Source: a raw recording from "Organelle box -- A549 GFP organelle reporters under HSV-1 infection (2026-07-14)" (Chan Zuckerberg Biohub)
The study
Live A549 human lung adenocarcinoma cells, each well carrying one GFP-tagged organelle marker (here NCLN, for endoplasmic reticulum), are left uninfected or infected with mCherry-tagged herpes simplex virus 1 (HSV-1) at MOI 3 and imaged on a spinning-disk confocal.

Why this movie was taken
It is one of 32 infected fields (wells C1, D1) filmed with this marker, alongside 16 uninfected control fields (A1, B1), as part of a collection recording several organelle markers with and without infection. It was not chosen for what it shows and may be uneventful. This field is infected. Top left: GFP-NCLN, the archive's maximum projection, which may not span the cells' whole depth. Top right: label-free phase, one plane. Bottom left: the virus's mCherry, which fills infected cells, one plane. Bottom right: Hoechst (DNA), one plane. Six frames, at 0, 3, 6, 9, 12 and 15 h after virus was added; 0.351 µm per pixel. Fixed contrast, gamma 0.7; the brightest parts can saturate. There is no correction for bleaching, drift or focus. Cells can move, divide or detach unseen between frames.

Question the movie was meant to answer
Do the ER marker, cell shape, viral mCherry signal and nuclear DNA stain change over 15 h after virus is added, and if so when and in which cells?

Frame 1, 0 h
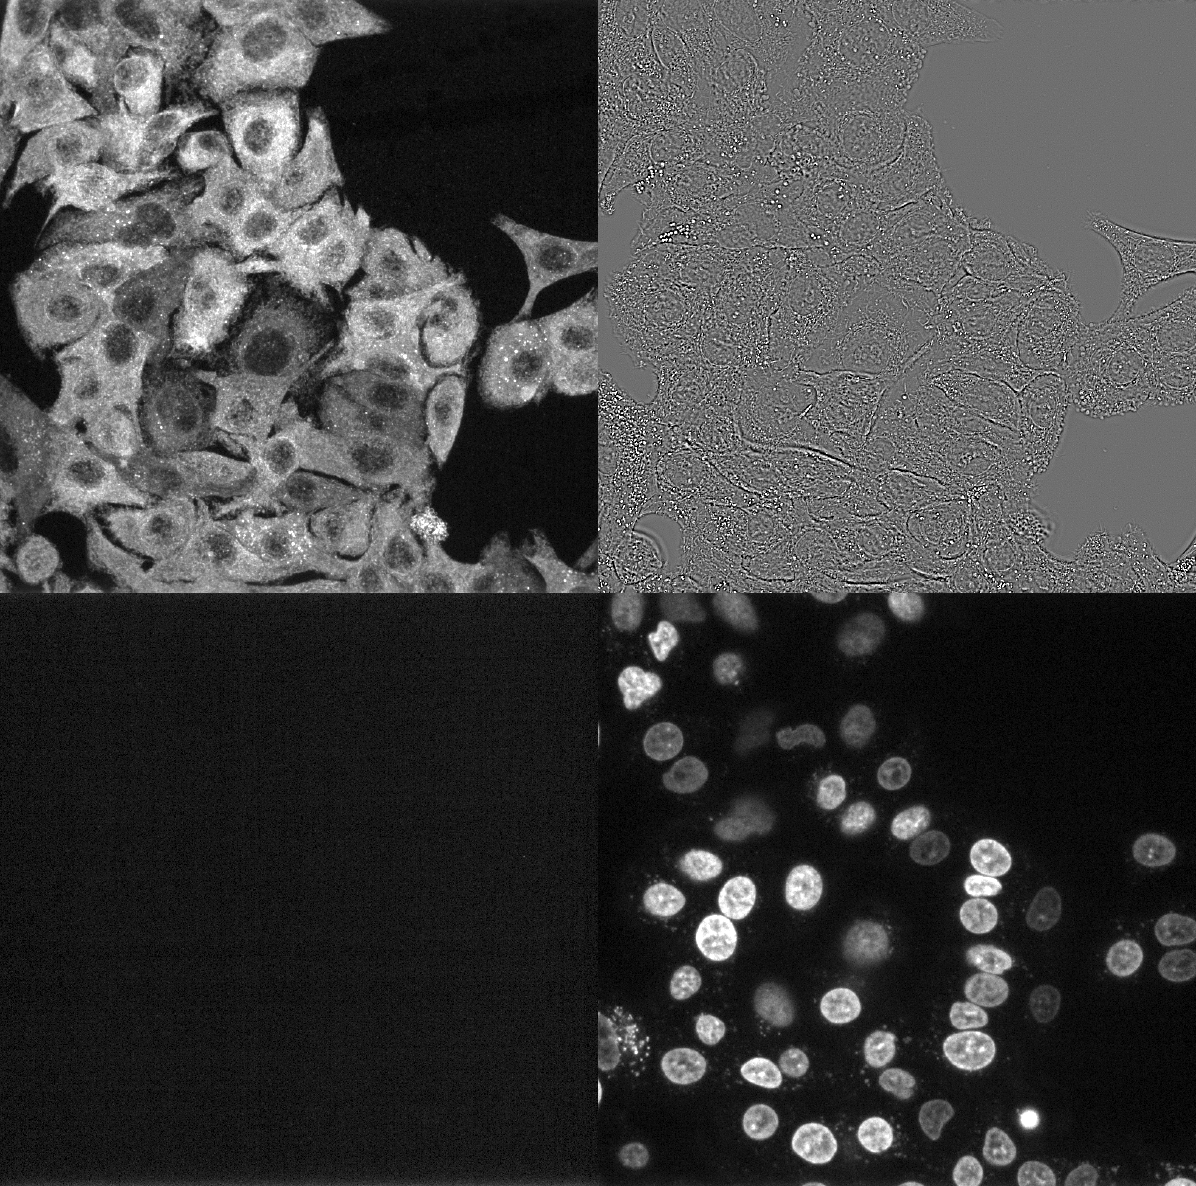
These A549 cells form a flat epithelial island with free edges, a few cells standing apart from it, and at time zero the virus has not yet visibly changed them. Their GFP tag is on nicalin (NCLN), an ER membrane protein that, in other work, partners with NOMO and TMEM147 at the translocon where ribosomes insert multi-span membrane proteins. Nicalin therefore marks the ER, which fills the cytoplasm right out to ragged cell margins and leaves the nuclei darker. Its level differs from cell to cell, probably through expression and cell thickness, and some cells carry bright puncta of unknown identity.

HSV-1 is known to fuse with the cell, send its capsid to a nuclear pore and replicate its DNA in the nucleus, while viral glycoproteins are made at the ER. The experiment asks whether this takeover reshapes ER, nucleus and cell. No cell yet shows mCherry, as expected before viral gene expression, so infected cells cannot be identified.

Most nuclei are oval with textured chromatin and dark, nucleolus-like gaps; a few are lobed or indented. One cell at the island's edge is probably already dying, its DNA compact and intensely stained within a shrunken, GFP-bright body. That death, at time zero, is unlikely to be viral.

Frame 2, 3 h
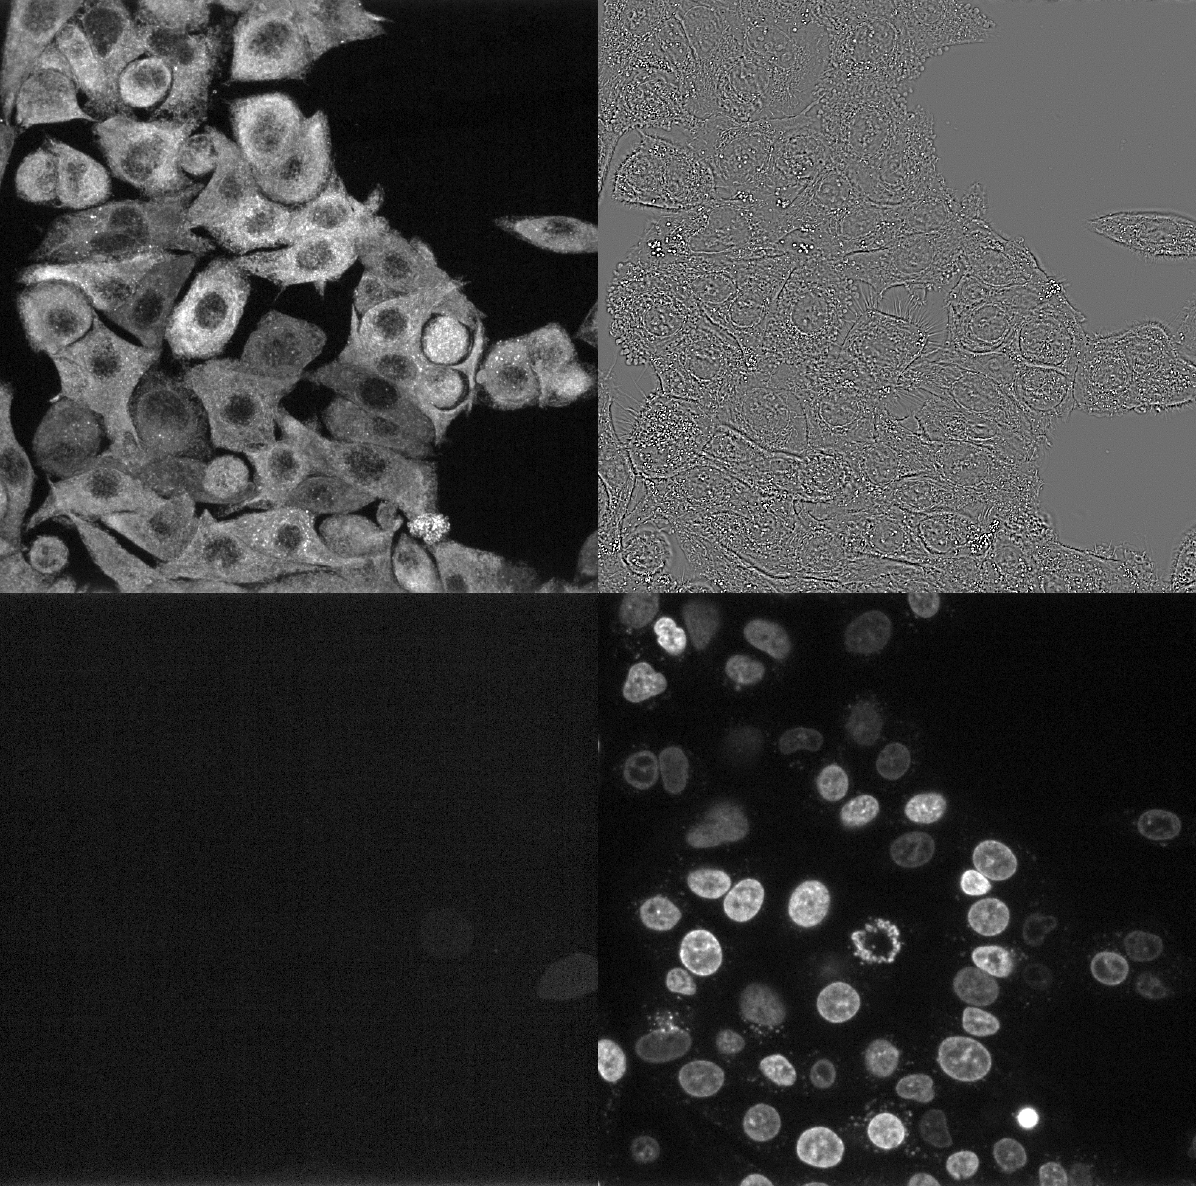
The first viral gene expression is now detectable. Faint mCherry fills two cells, one that has rounded up at the island's right margin and one in the small cluster beyond it. A lag of up to three hours fits the time HSV-1 needs to enter, reach the nucleus and begin making protein.

More widely, cells are losing spread area, from about 70% to 64% of the field. The ER gathers into smoother, more compact bodies, gaps open inside the island, the isolated branched cell becomes a spindle, and several cells round up. Most of these lack clear mCherry. Two uninfected fields imaged alike instead spread further over these three hours, so ordinary motility or imaging stress is an unlikely cause; early infection below detection, or something else in the inoculum, fits better. The rounded mCherry cell has a small, dim nucleus with DNA concentrated at its rim, perhaps early chromatin displacement. A cell at the left, with mCherry hardly above background, shows a similar DNA rim.

One large cell, without mCherry, has gathered its DNA into a lumpy ring and pulled in, leaving retraction fibres. This is probably prometaphase seen end-on rather than viral chromatin margination.

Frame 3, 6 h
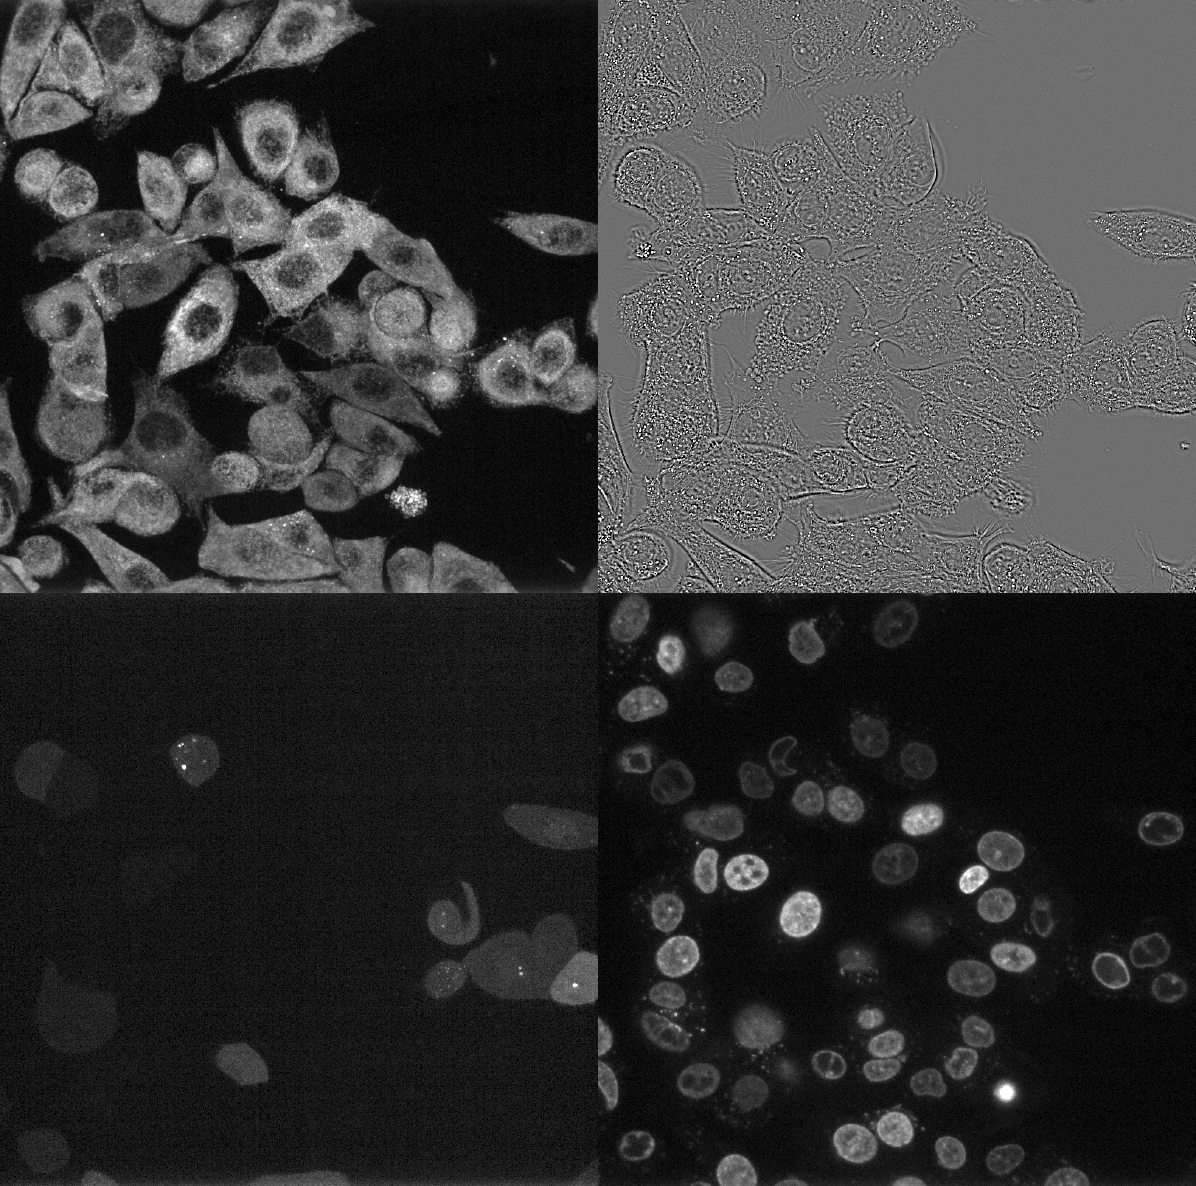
HSV-1 gene expression has spread to about a dozen cells, and their nuclei are being reorganised. mCherry now fills the isolated spindle, the cluster beyond the island and scattered, mostly rounded cells within it, at levels that differ widely from cell to cell, probably through viral dose and entry timing. In the spindle, several cluster cells and some of the rounded cells, DNA has moved to a thin nuclear rim around a dim centre; one mCherry-positive cell has a crescent nucleus. Viral replication compartments are known to expand and push host chromatin outward (PMC6832731), which supports the earlier hint of margination. Bright mCherry puncta lie inside the DNA rim in several of these cells, including the crescent nucleus, so many are intranuclear; their composition is unidentified.

The spindle retracted before it became positive, so early infection may explain some of the retraction. Gaps widen around mCherry-negative cells too, whereas uninfected fields keep spreading, so these cells are probably also responding to the virus or its inoculum. In rounded cells the ER is packed into smooth bodies, probably as a result of shape change.

The DNA ring is gone and two dim cells flank its place, so that cell may have divided.

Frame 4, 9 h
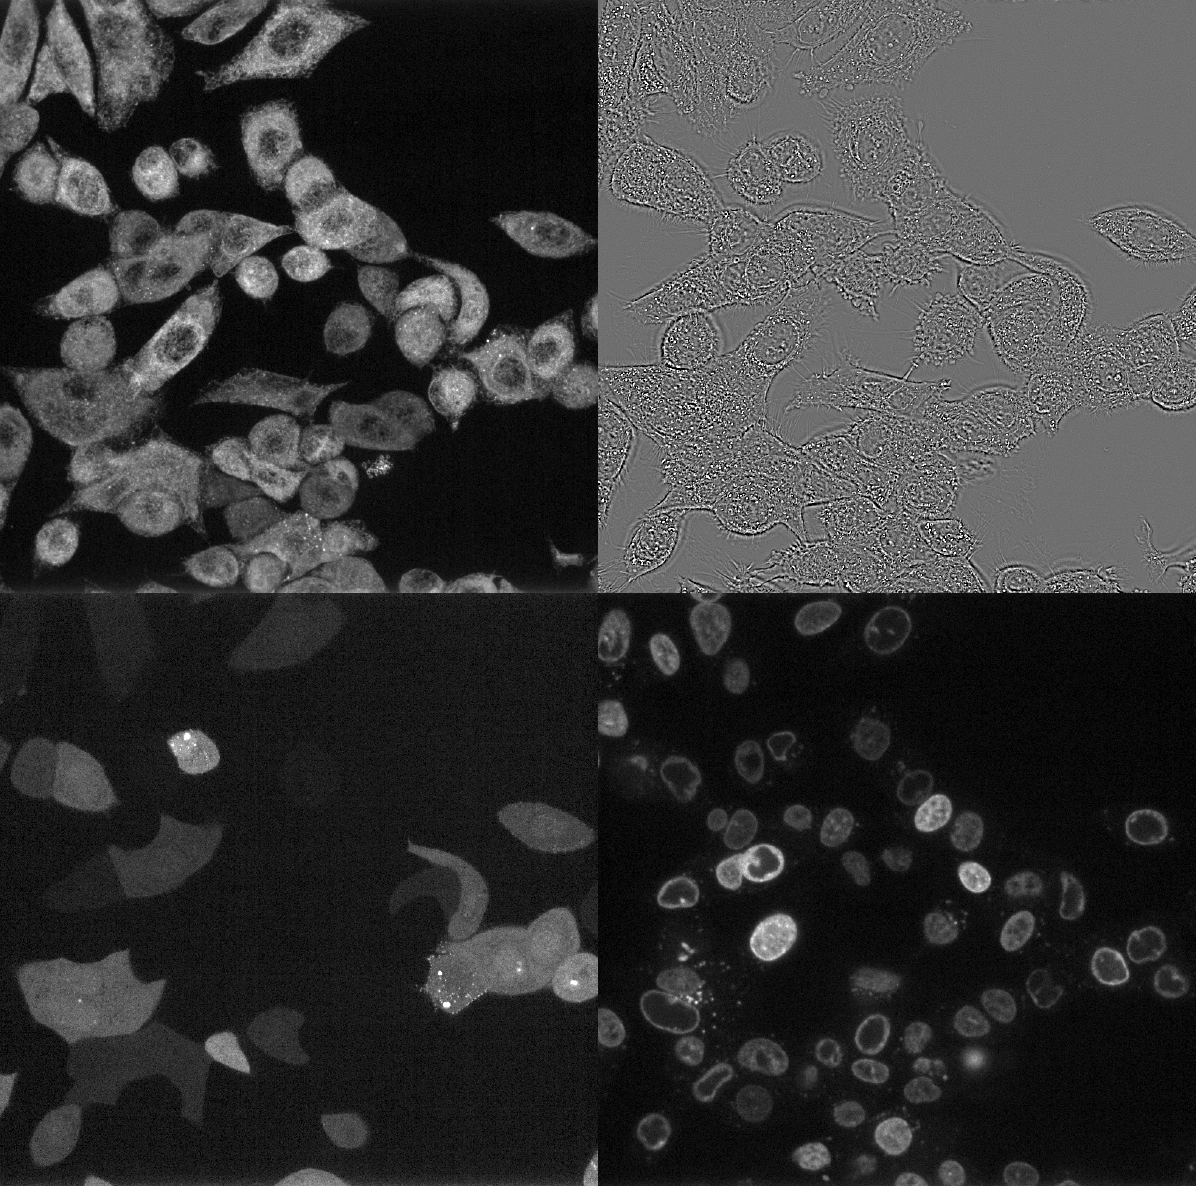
HSV-1 gene expression now reaches about two dozen cells. mCherry has risen in the spindle, the outlying cluster and the left-hand cells that were barely positive at 6 h. Later-positive cells probably received less virus or started expression later; new spread between cells is also possible this late, but cannot be separated here.

Nuclear remodelling follows infection more closely than rounding does. A large, still-spread cell at the left has a big nucleus with a thin DNA rim and empty-looking centre, as does a faintly positive spread cell at the top. Chromatin margination therefore does not need cell rounding, consistent with expanding replication compartments. The top cell's DNA was already partly at the rim at 6 h, before any mCherry, and a small rounded cell now shows a rim with mCherry hardly above background. Early infection can thus remodel a nucleus before the reporter is clear, and may explain other mCherry-negative cells that have rounded as the central gaps widen. A mCherry-negative elongated cell nearby keeps a bright, filled, textured nucleus.

NCLN persists without obvious loss. The ER mostly follows cell shape, packed in round bodies and extended in spread ones; its puncta also occur in mCherry-negative cells, so they do not mark infection.

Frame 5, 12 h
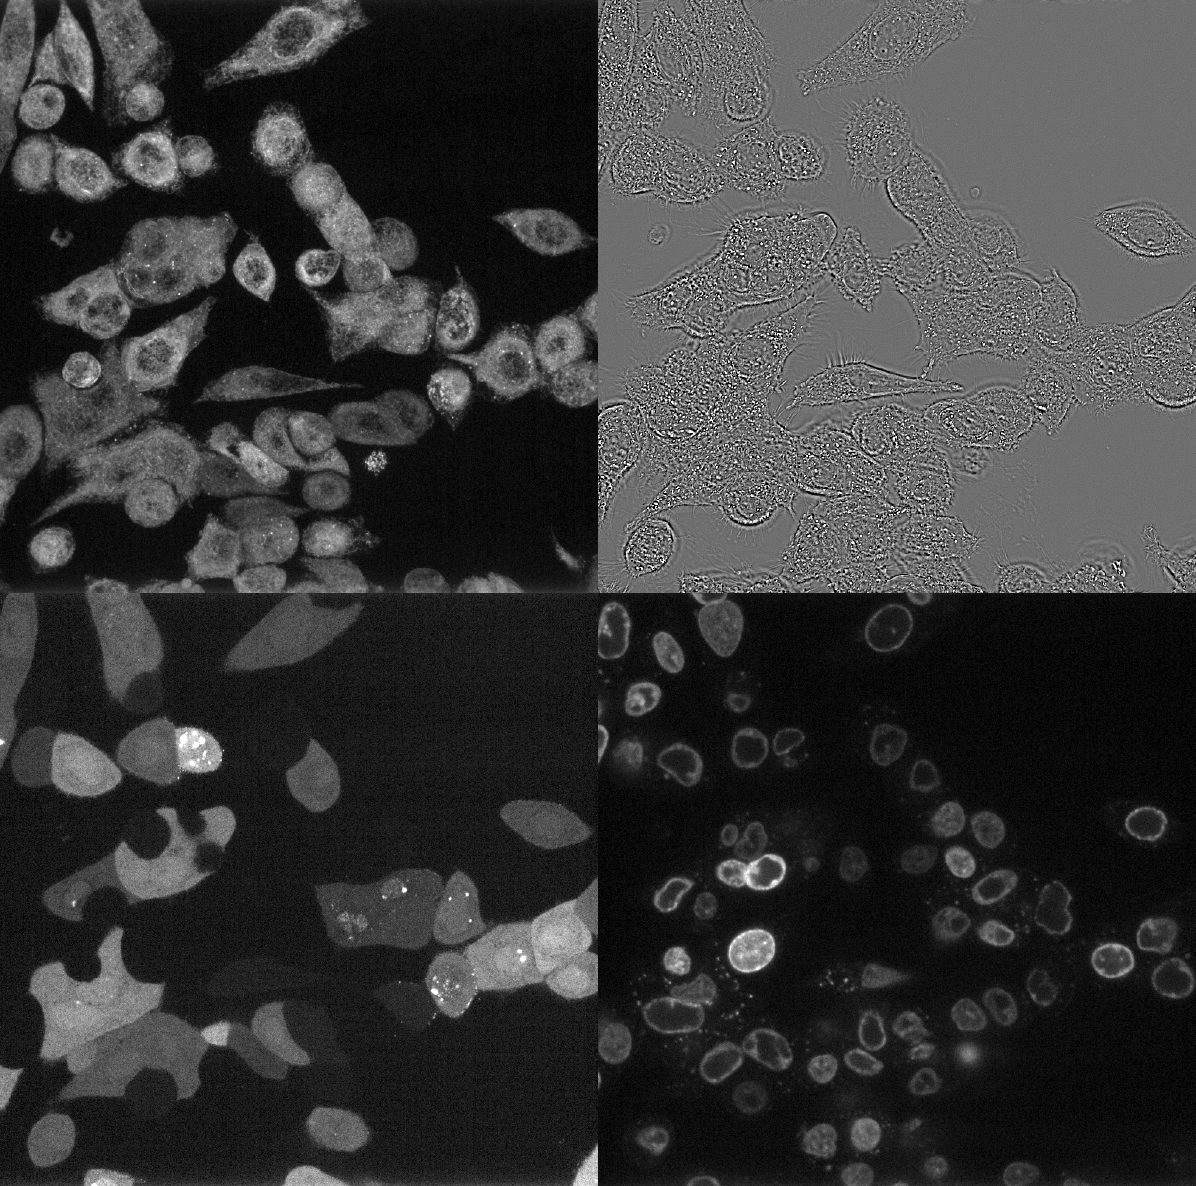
HSV-1 gene expression is still deepening and recruiting cells, now about two-thirds of those in view, and nuclear remodelling mostly follows it. mCherry has risen in the upper spread cells and left-hand cells. One upper cell, barely detectable at 9 h, is now clearly positive, and its previously textured nucleus shows a DNA rim around a dimmer centre. The small rounded cell that had a rim but hardly any mCherry at 9 h is now clearly positive too. Similar rims appear in more infected nuclei, consistent with expanding replication compartments, but not in all: a bright upper spread cell keeps a large, evenly filled nucleus.

Several rounded cells remain mCherry-negative beside brightly infected neighbours, whose cytoplasm curves around them with sharp edges, so these pairs have not fused. At an effective MOI of 3, about 95% of cells should receive virus, so the negatives may reflect lower effective dose, or blocked or slow infection.

On the right, crowded cells now share a broad, nearly even mCherry area containing three nuclei, two with mCherry foci inside them; fusion is possible, but overlap is not excluded. A neighbouring infected cell has coarse ER patches around a lobed nucleus, possibly ER remodelling beyond shape change. NCLN otherwise persists.

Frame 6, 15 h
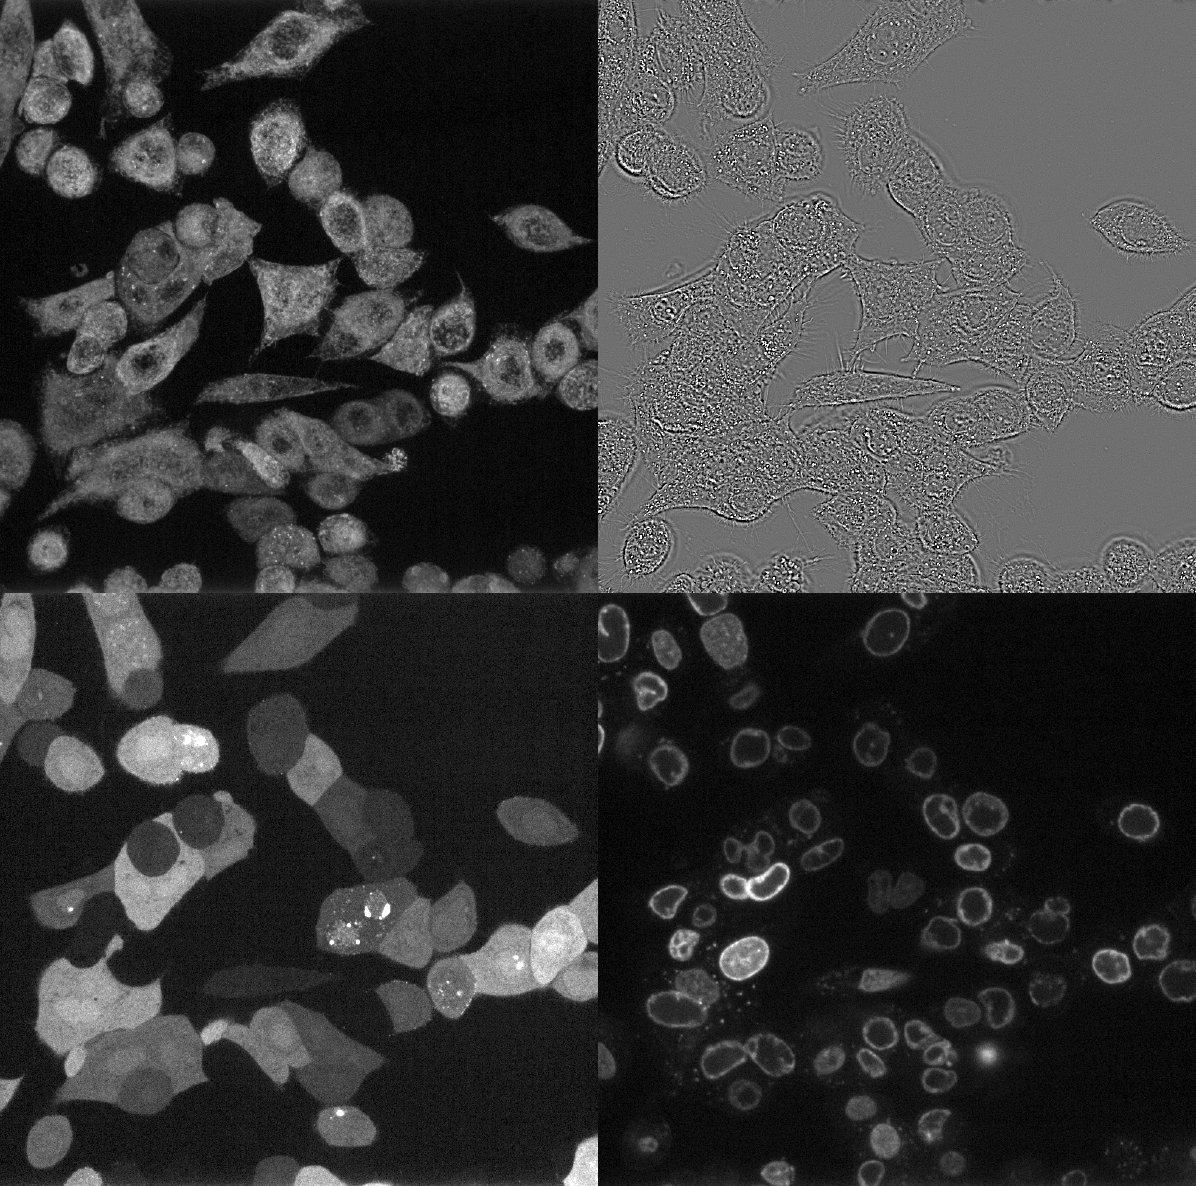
By 15 h HSV-1 gene expression is detectable in over 80% of cells in view. mCherry deepens in infected cells and appears faintly in rounded cells that were negative, including the central chain and those nestled against bright spread cells. Slow, undetected infection could therefore explain much of the earlier rounding, although spread from infected neighbours could equally explain late positives.

In the central chain, two filled, textured nuclei now look larger, with DNA rims around dim centres, while mCherry is still weak, consistent with growing replication compartments. About two-thirds of mCherry-positive nuclei now have a clear rim and no mCherry-negative one does; a bright upper spread cell still has a filled nucleus. Below the chain, where two compact mCherry-negative cells lay at 12 h, there is now one star-shaped spread body with two faint nuclei side by side and no rims. The pair has probably spread again and drawn together, though fusion is not excluded.

The broad mCherry area on the right resolves into sharply bordered cells of different brightness, which weakens fusion. In one, large mCherry foci lie just inside the DNA rim, so they are intranuclear, perhaps aggregates or parts of replication compartments. NCLN persists and still mostly follows cell shape, so nuclear remodelling remains the clearer sign of infection.

